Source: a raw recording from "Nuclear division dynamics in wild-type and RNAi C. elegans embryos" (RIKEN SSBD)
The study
A collection of 3D time-lapse DIC recordings of early C. elegans embryos, either wild type (N2) or with one gene silenced by RNAi, made to measure nuclear division dynamics.

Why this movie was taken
It is one recording of the collection, an embryo after RNAi of tag-170 (C05D11.3); wild-type recordings are available for comparison. It was not chosen for what it shows and may be uneventful. Imaging is label-free DIC, so there is no fluorescent marker and grey levels do not report any molecule. The six panels are six focal planes of the same embryo, 3.5 µm apart, in reading order (left to right, top row then bottom row); a nucleus can pass from one panel to the next. Scale 0.158 µm per pixel. Anterior is not marked. There are 178 frames, 40 s apart, from 0 to 118.0 min; time since fertilisation is not recorded. Each frame was shrunk and divided by its median brightness, so overall brightness changes over time are not informative. 146 frames are missing and appear black, leaving about 32 usable ones, so many events may fall in gaps. The RNAi delivery method and knockdown efficiency are not given.

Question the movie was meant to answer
When and where do nuclei divide in an early embryo after tag-170 RNAi, and does this differ from wild type?

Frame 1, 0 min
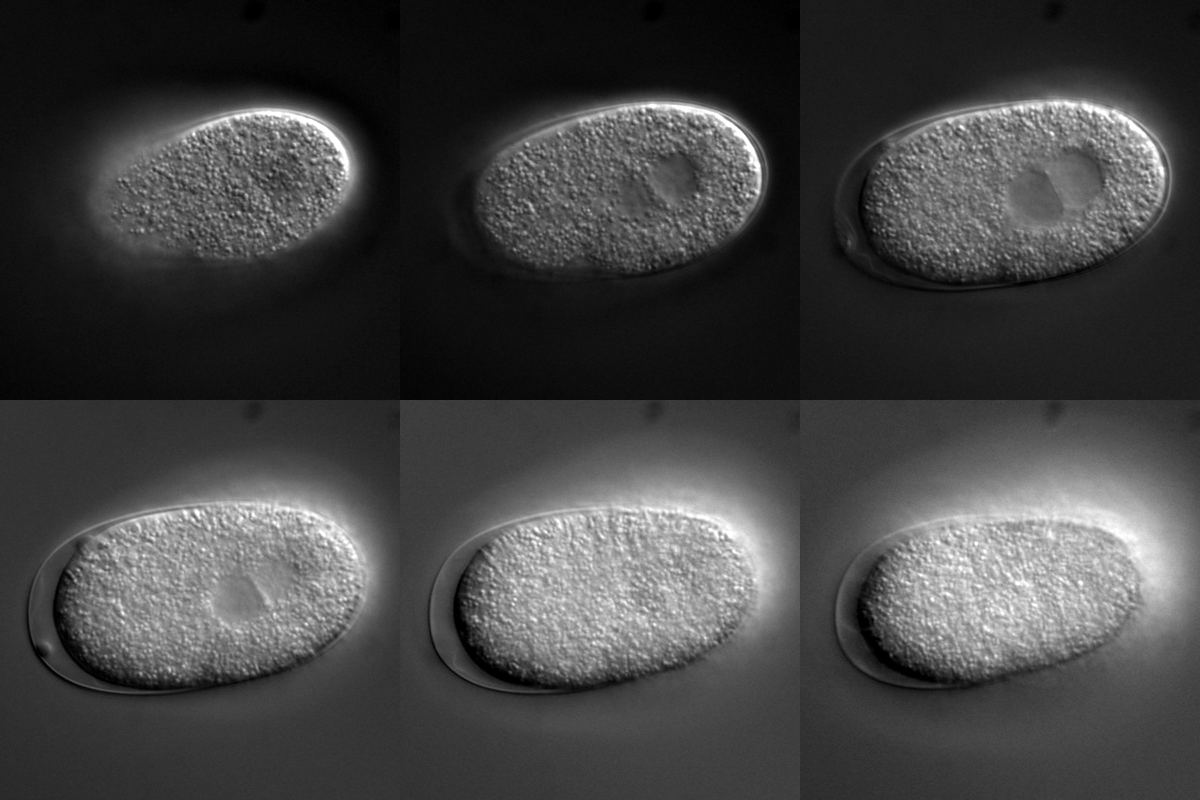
This is a one-cell *C. elegans* embryo inside its eggshell. Yolk granules fill its cytoplasm, and the nuclei stand out in DIC as smooth areas that exclude them. In wild type, the sperm brings in the centrosomes and sets the posterior pole. The maternal pronucleus travels along microtubules with dynein to meet the paternal one, and the pair then centres and rotates onto the long axis. PAR polarity next biases cortical pulling on the spindle, so the first division yields a larger AB and a smaller P1, which divide out of step. tag-170 encodes a conserved thioredoxin-like, phosducin-related protein, linked in other work to proper microtubule organisation. Its knockdown therefore tests migration, spindle assembly and division timing, though knockdown strength here is unknown.

The pronuclei have now met but not yet centred. Two smooth discs press together along a flat, oblique boundary in the middle planes, well off-centre, so migration has succeeded. Both outlines remain distinct, with no spindle or furrow, consistent with late prophase before envelope breakdown. In wild type they meet in the posterior half, so the nearer end is probably posterior. A small body in the wide gap at the opposite end may be a polar body, which would support this.

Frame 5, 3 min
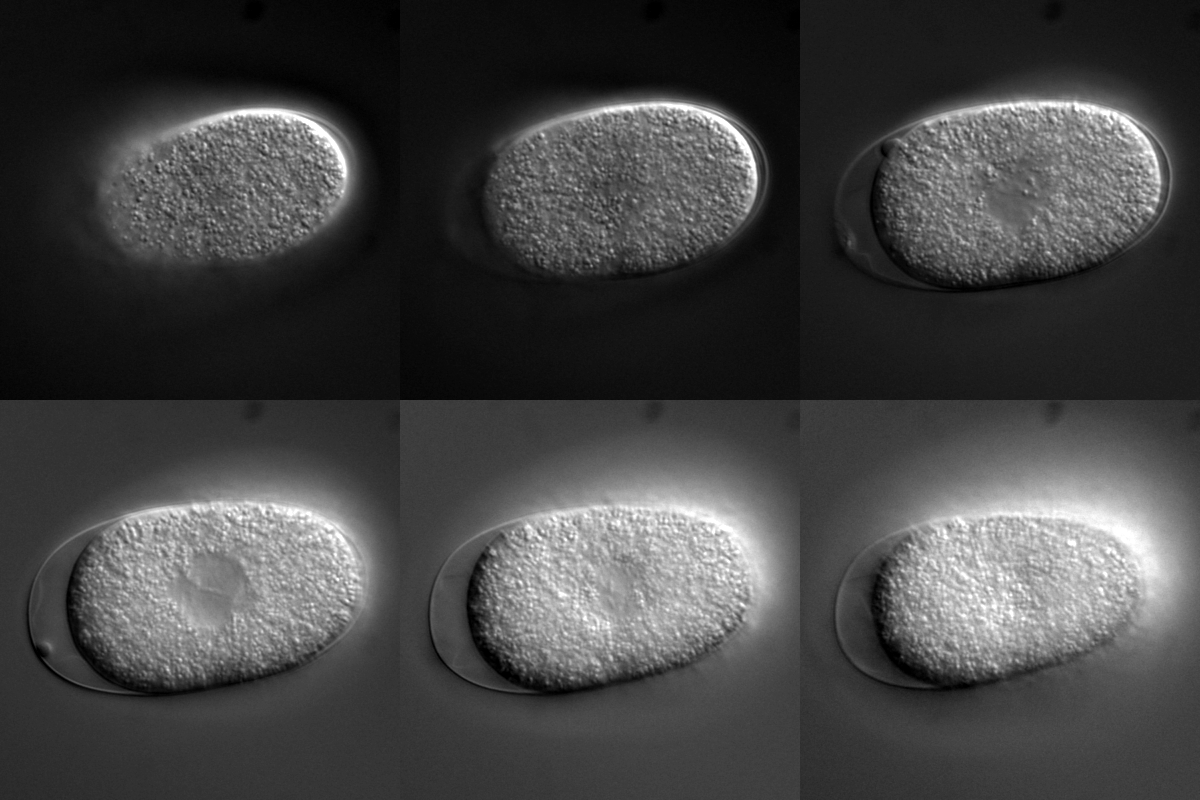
The pronuclei have centred and turned together, putting them in position to build the first spindle. In the middle planes the pair now lies near mid-length of the cell. Their shared boundary, earlier set across the long axis, now runs almost along it. In wild type the two centrosomes sit at opposite ends of this boundary, so the turn would point the future spindle along the anterior-posterior axis. Dynein pulling on astral microtubules normally drives both movements, so those forces probably still work after this RNAi.

The nuclear edges have become ragged, and in one plane granules lie over or within the clear area, suggesting that the envelopes are beginning to break down. The line between the pronuclei persists, which fits wild type, where the membranes between them break down late. No spindle or furrow is recognisable. The cell has also drawn back from the presumed anterior shell, widening that gap, perhaps through cortical contraction or rounding as mitosis begins.

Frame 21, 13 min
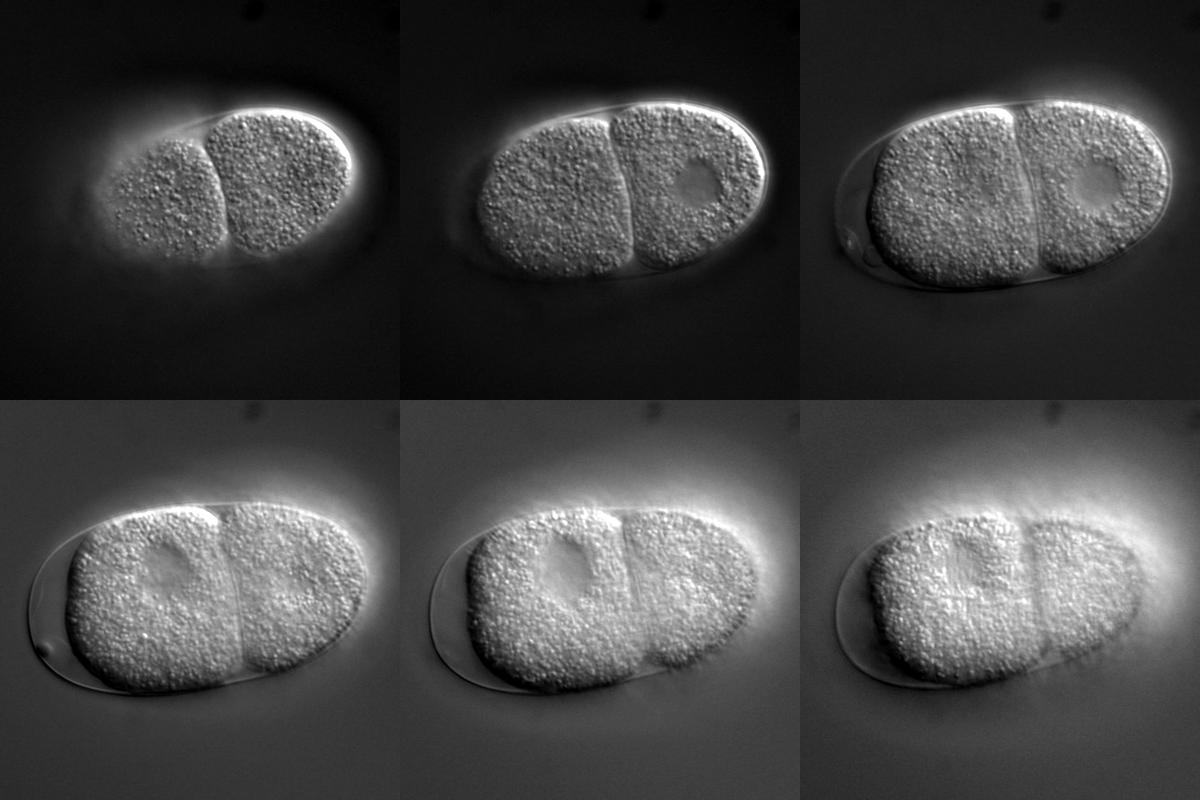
The first mitosis and cytokinesis finished within this unsampled interval, giving two cells that have rebuilt their nuclei. A complete membrane now crosses the embryo, and each side holds a smooth, granule-free nucleus. The cell on the presumed anterior side is visibly larger, as expected for AB beside P1. In wild type, PAR polarity strengthens cortical pulling on the posterior side, displacing the spindle and the furrow it positions. Spindle function and polarity therefore seem largely intact after this RNAi.

The nuclei show no sign of division yet, so both cells are in interphase or early prophase. P1's nucleus is round, while AB's is tapered and off-centre near one side, perhaps shaped by its centrosomes. They lie in different planes, roughly 7 µm apart in depth, so the spindle may have been tilted or the nuclei may have moved afterward.

The anterior gap persists after mitosis, which weakens my earlier suggestion of mitotic rounding as its cause.

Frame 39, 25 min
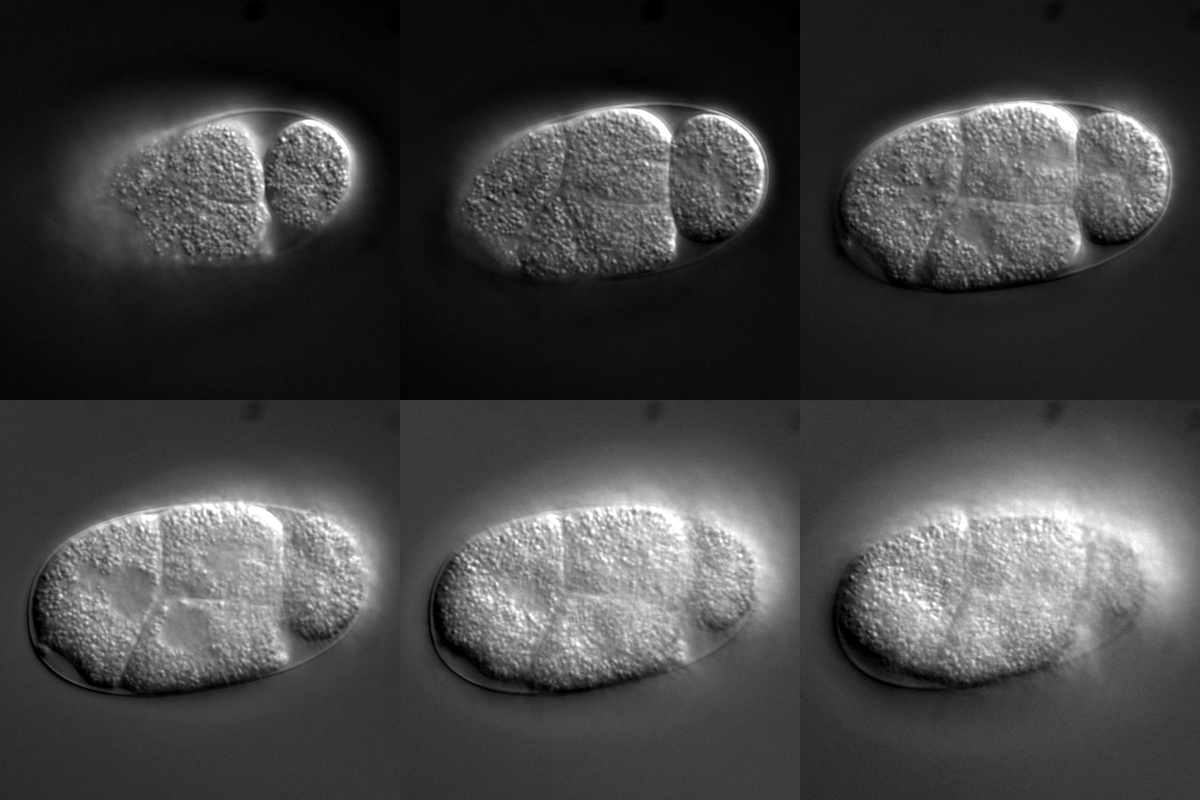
Both cells have completed their second mitosis in this unsampled interval, making a four-cell embryo in the wild-type diamond arrangement. One large cell fills the presumed anterior end, two sit side by side in the middle, and the smallest, rounded cell lies opposite. By position these are ABa, ABp with EMS, and P2. The small P2 supports the assigned axis and suggests that P1 also divided asymmetrically after this RNAi.

ABa and the lower middle cell hold clear nuclei facing each other across an oblique membrane, whereas the upper middle cell and P2 show only small, indistinct clear zones. The first pair are therefore probably the AB daughters, with EMS above and its nucleus, like P2's, still re-forming. That would fit AB dividing before P1, although neither division was seen.

The anterior gap has nearly closed while space has opened around P2, probably because the AB spindle's elongation, confined by the eggshell, pushed the cells into new positions.

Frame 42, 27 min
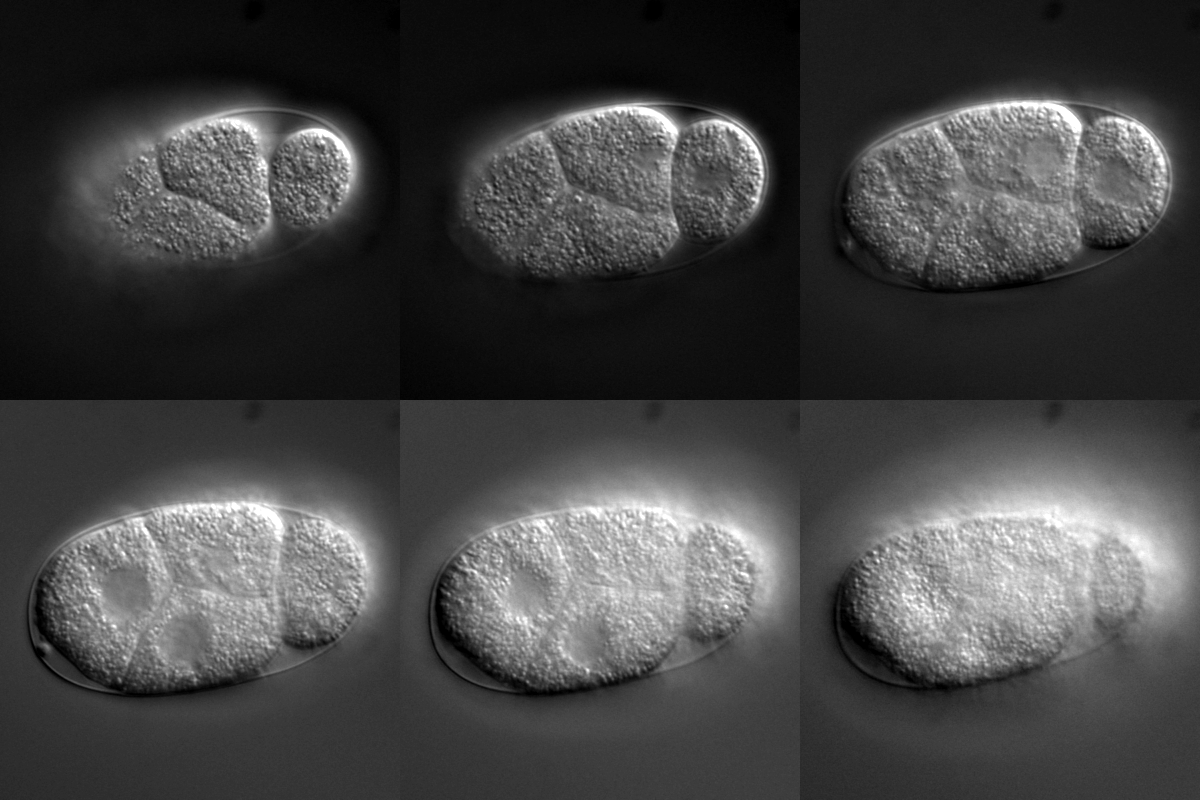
The four cells are settling into interphase, and the slower pair has now caught up in rebuilding nuclei. P2 and the upper middle cell, which had only vague clear zones, each show a distinct granule-free nucleus in the shallower planes, while those of ABa and the lower middle cell are rounder and better defined. The upper cell's nucleus lies toward P2, as expected for sisters re-forming nuclei after a shared division. This strengthens the identification of that cell as EMS and the lower one as ABp, and the inference that AB divided before P1, a wild-type-like order after this RNAi.

The cells are also adjusting their contacts. EMS pushes forward against ABa, and in the shallow planes the EMS–ABp boundary has tilted, probably as cortical tension and adhesion rebalance after cytokinesis. P2 abuts EMS and ABp; in wild type such contacts allow P2 to signal through Wnt to EMS and Notch to ABp, though DIC cannot show signalling.

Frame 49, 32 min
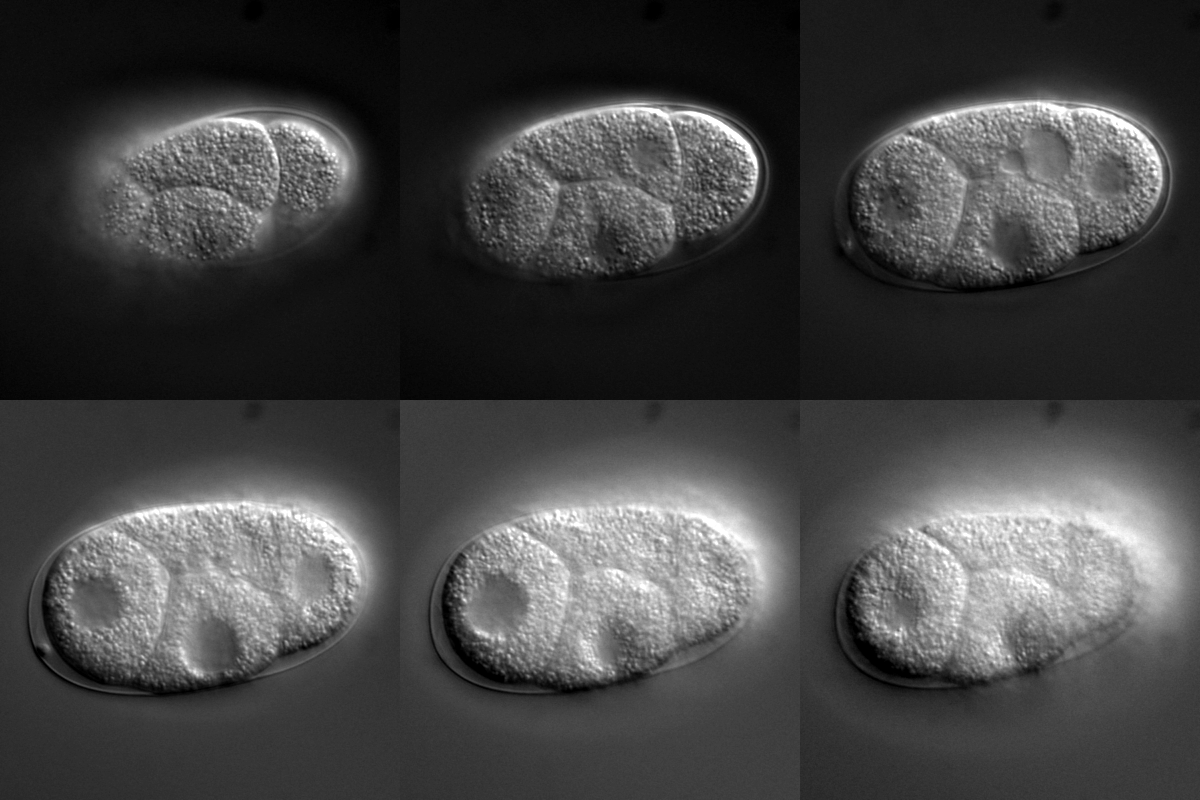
The AB daughters are rounding up, probably as they approach their next mitosis. ABa and ABp now have strongly convex borders that push into EMS, where the contacts were straighter at 27 min. This suggests their cortical tension has risen above that of EMS, which deforms around them. Their nuclei remain smooth and granule-free, with no furrow or recognisable spindle, so late interphase or prophase is likely. ABp's clear zone spans most planes, more depth than a nucleus should fill; centrosomes above and below it could contribute, as could out-of-focus blur.

P2 has lost its rounded shape and flattened broadly against EMS, consistent with adhesion spreading after cytokinesis. EMS's nucleus is larger and sharper and lies close to P2. A small smooth body beside it, on its anterior side, is probably a centrosome region, but a nuclear lobe or micronucleus from faulty segregation cannot be excluded. One frame cannot establish an RNAi defect.

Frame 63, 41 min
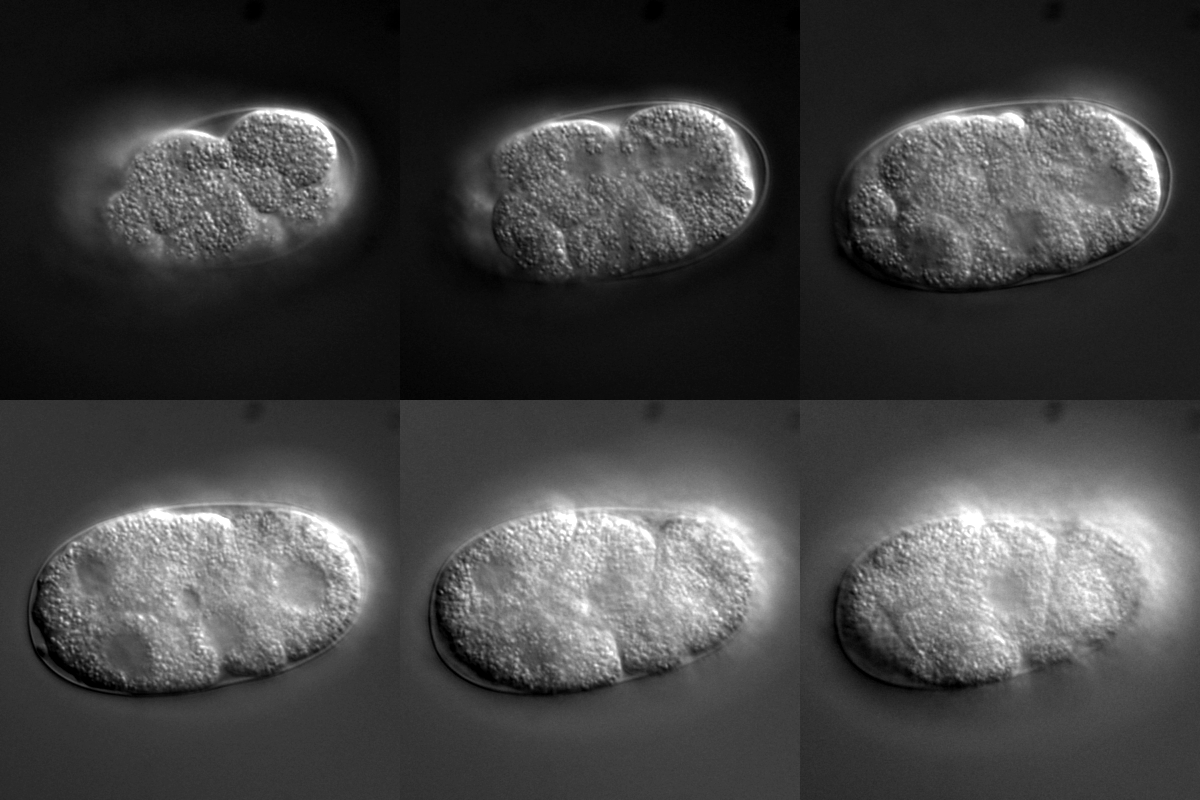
The AB daughters have divided within this nine-minute gap, supporting the earlier reading that they were nearing mitosis. The territory of ABa now holds two separate clear nuclei, probably ABal and ABar. In the former ABp region, clear zones lie near mid-depth and in the deepest plane, suggesting that its daughters separated partly through the depth of the embryo. In wild type both spindles start roughly left–right and then skew, so cortical flow and spindle elongation within the tight shell probably helped crowd and displace the cells.

EMS has probably divided too: a deep cleft now splits the flank it occupied into two rounded lobes. This would be the MS–E boundary, although a shifted EMS–P2 contact is possible because no spindle was seen. A large clear nucleus near the posterior end is probably P2's, still undivided. That fits the wild-type order, AB daughters before EMS before P2, but the gap hides the exact timing.

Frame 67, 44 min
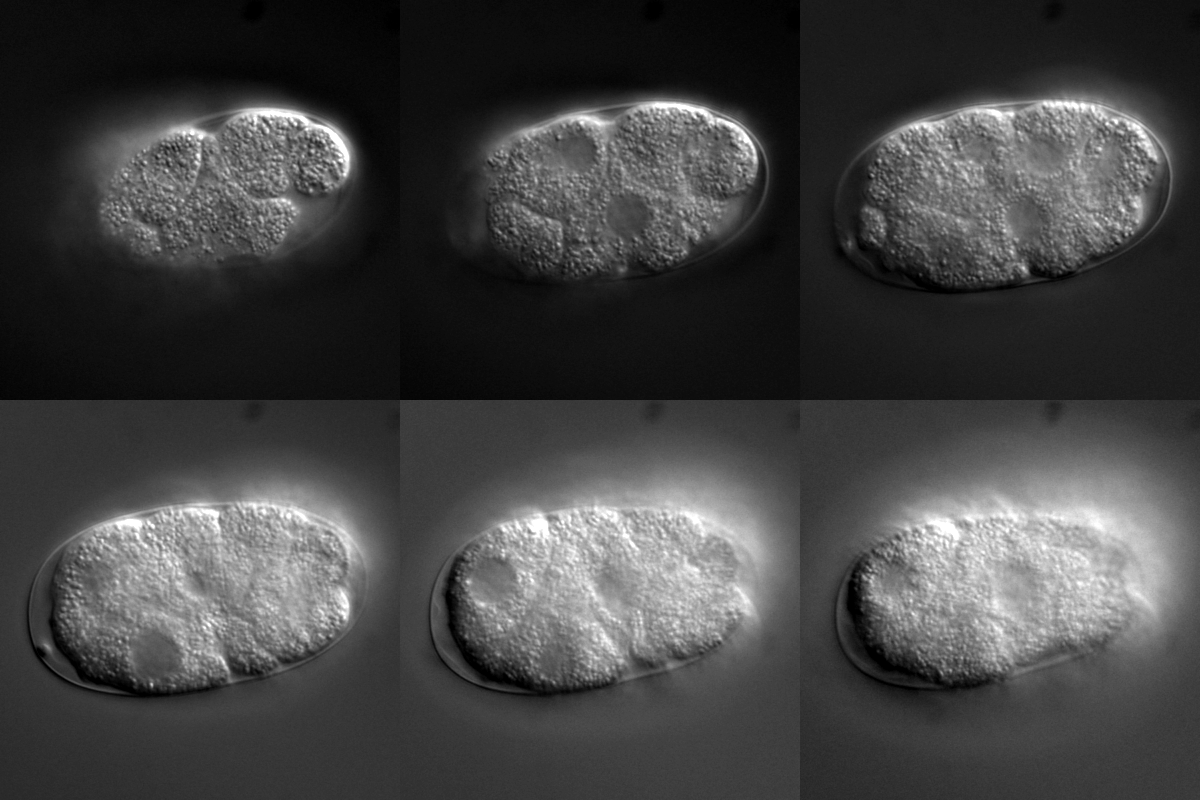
P2 has entered mitosis, and EMS has completed its division. The large nucleus near the posterior pole is gone. A notch marks that end, and a small rounded cell sits beside the E territory in the shallowest planes. P2 is therefore probably cleaving into C and P3, although neither a spindle nor paired daughter nuclei are clear. Loss of the nucleus alone would show only envelope breakdown, so the furrow is less certain.

On either side of the deep flank cleft, vague clear areas have become distinct nuclei, probably those of MS and E. This strengthens the earlier reading of the cleft as the MS–E boundary and supports the wild-type-like order of EMS before P2.

One ABa-daughter nucleus has moved deeper as the cells repack. The anterior cells have drawn back from the shell, probably through changing cortical tension. A small granular body there briefly rounded out and then lay flatter against the cells; it could be a cortical bleb or a polar body.

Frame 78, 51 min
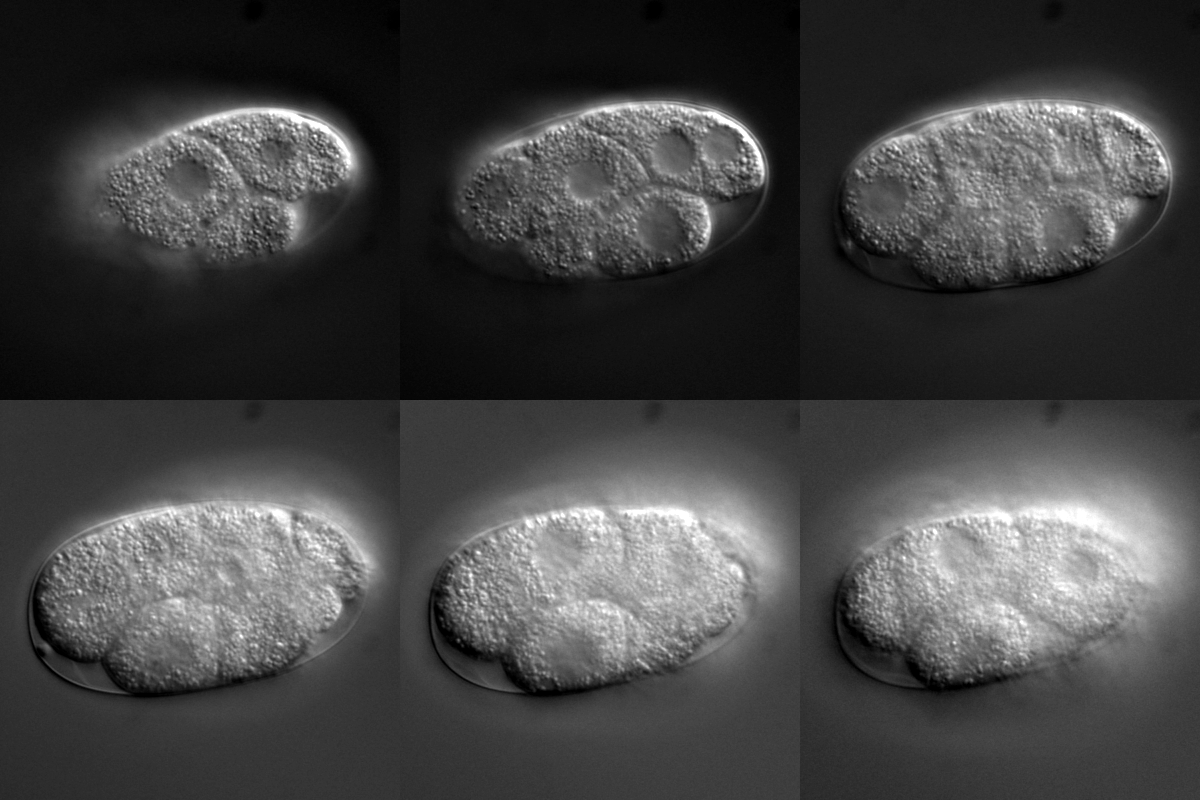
The embryo has reached about the eight-cell stage, and its cells are now between divisions. About eight smooth nuclei can be followed through the planes, though deep blur makes the count uncertain. Near the posterior tip, a small nucleus now sits beside a larger one, and a boundary in the middle planes cuts off the tip. By position they are probably P3 and E, with C's nucleus in the deepest plane, so P2's division has probably finished. The membrane between the pair is unclear in the shallower planes, so one cell with two nuclei is not excluded.

The cells have also repacked. The deep MS–E cleft has closed into a broad oblique contact and the flank is smooth, probably because adhesion spread after cytokinesis. An AB daughter has refilled the anterior end. Another, whose nucleus lay in the former ABa territory at 44 min, bulges as a dome on the flank opposite MS and E, leaving a pocket between the two. Its nucleus persists, so this may be cortical tension rising before the next AB mitosis. Nothing here clearly departs from the wild-type pattern.

